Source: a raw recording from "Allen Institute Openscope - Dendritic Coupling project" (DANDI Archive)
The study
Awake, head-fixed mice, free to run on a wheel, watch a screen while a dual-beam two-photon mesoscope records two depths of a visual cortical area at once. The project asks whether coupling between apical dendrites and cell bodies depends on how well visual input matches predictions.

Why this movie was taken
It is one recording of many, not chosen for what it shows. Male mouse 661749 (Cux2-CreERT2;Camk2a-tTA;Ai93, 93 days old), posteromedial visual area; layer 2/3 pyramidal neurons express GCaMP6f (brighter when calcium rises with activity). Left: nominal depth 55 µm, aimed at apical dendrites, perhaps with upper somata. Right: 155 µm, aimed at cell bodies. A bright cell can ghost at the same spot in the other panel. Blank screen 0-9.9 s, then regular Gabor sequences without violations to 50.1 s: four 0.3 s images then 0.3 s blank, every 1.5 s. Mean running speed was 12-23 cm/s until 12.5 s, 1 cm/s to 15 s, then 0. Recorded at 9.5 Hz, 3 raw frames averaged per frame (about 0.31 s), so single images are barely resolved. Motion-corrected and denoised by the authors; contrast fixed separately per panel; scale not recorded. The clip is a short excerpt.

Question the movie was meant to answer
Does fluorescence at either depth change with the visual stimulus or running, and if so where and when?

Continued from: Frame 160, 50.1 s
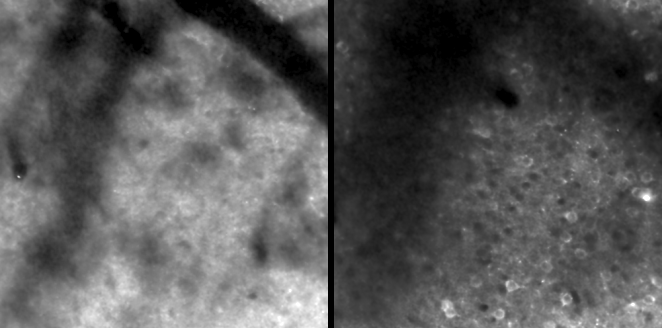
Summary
Layer 2/3 pyramidal neurons let calcium in when they spike, GCaMP6f brightens, and clearance dims it again. While the mouse ran before a blank screen, scattered somata flared, one intensely at 7.2-7.6 s, over small swings in the neuropil. Around the first Gabor onset (9.9 s) activity rose broadly: neuropil at both depths climbed 7-8% by 10.4-10.7 s, and about 10-12 of 61 detected sites at the cell-body depth were active at a time, against 1-4 before. This lasted to 12.6 s and dropped by about half as running stopped, then declined slowly with small upswings (33.7 s). At rest, firing was sparse. A shaded lateral soma rose just after some sequence onsets; a soma at the margin of the well-lit tissue, which had also flared while running (1.3 s), fired repeatedly (25.2, 30.9, 34.0, 43.2, 46.3-47.3 s). Branches beside the large vessel, probably apical tuft, lit up near 15.8, 32.8 and 39.4 s.

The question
Yes, with limits on cause. Both depths brighten together around the first Gabor onset during running and fall within a second of the stop. Running alone did not sustain this (neuropil was low at 5.7-9.1 s), and images alone did not at rest, where neuropil shows no 1.5 s rhythm. That fits visual responses amplified by running, as in V1 (PMC5030095), although in some higher visual areas more cells are suppressed than enhanced by running (PMC8967903). In a different mouse that was running (rec_15985499), fluorescence also rose at the first Gabors and a 1.5 s rhythm was detectable; two recordings with little or no running at onset (one from this mouse) showed no such rise. With one onset and one stop here, arousal, adaptation and brain movement remain possible; the lift also begins in the frame before onset. At single-cell level, the shaded lateral soma follows sequence onset intermittently: its rises cluster at one phase more than in any of 2,000 reshuffled traces. The vessel-side branches do not follow onsets reliably.

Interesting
1. The vessel-side branches lit up three times with a streak and spot at the cell-body depth, whose smaller event at 45.1 s left the branches dark. They may belong to one neuron, with only stronger events reaching the tuft visibly, or to coactive cells. The pairing is fairly convincing, a physical connection is not. Correlating traces across the full recording, then tracing the branches in a z-stack, would test this.

2. Of the 61 sites, 41 were never clearly active after 15 s, including all six in the corner beyond the shaded tissue, whereas the shaded lateral soma was active only at rest. Different cells may be recruited in different behavioural states. Confidence is moderate for the difference and low for its cause: there was one transition, close to the change from blank to Gabors. Many starts and stops on both screens, with pupil tracking, would test it.

3. The lateral-edge soma stayed bright throughout, without a clear ring. It could have high expression, nuclear indicator or raised calcium from poor health. The persistence is certain, the cause is not. A structural z-stack, tracking over days and post-mortem staining could separate these.

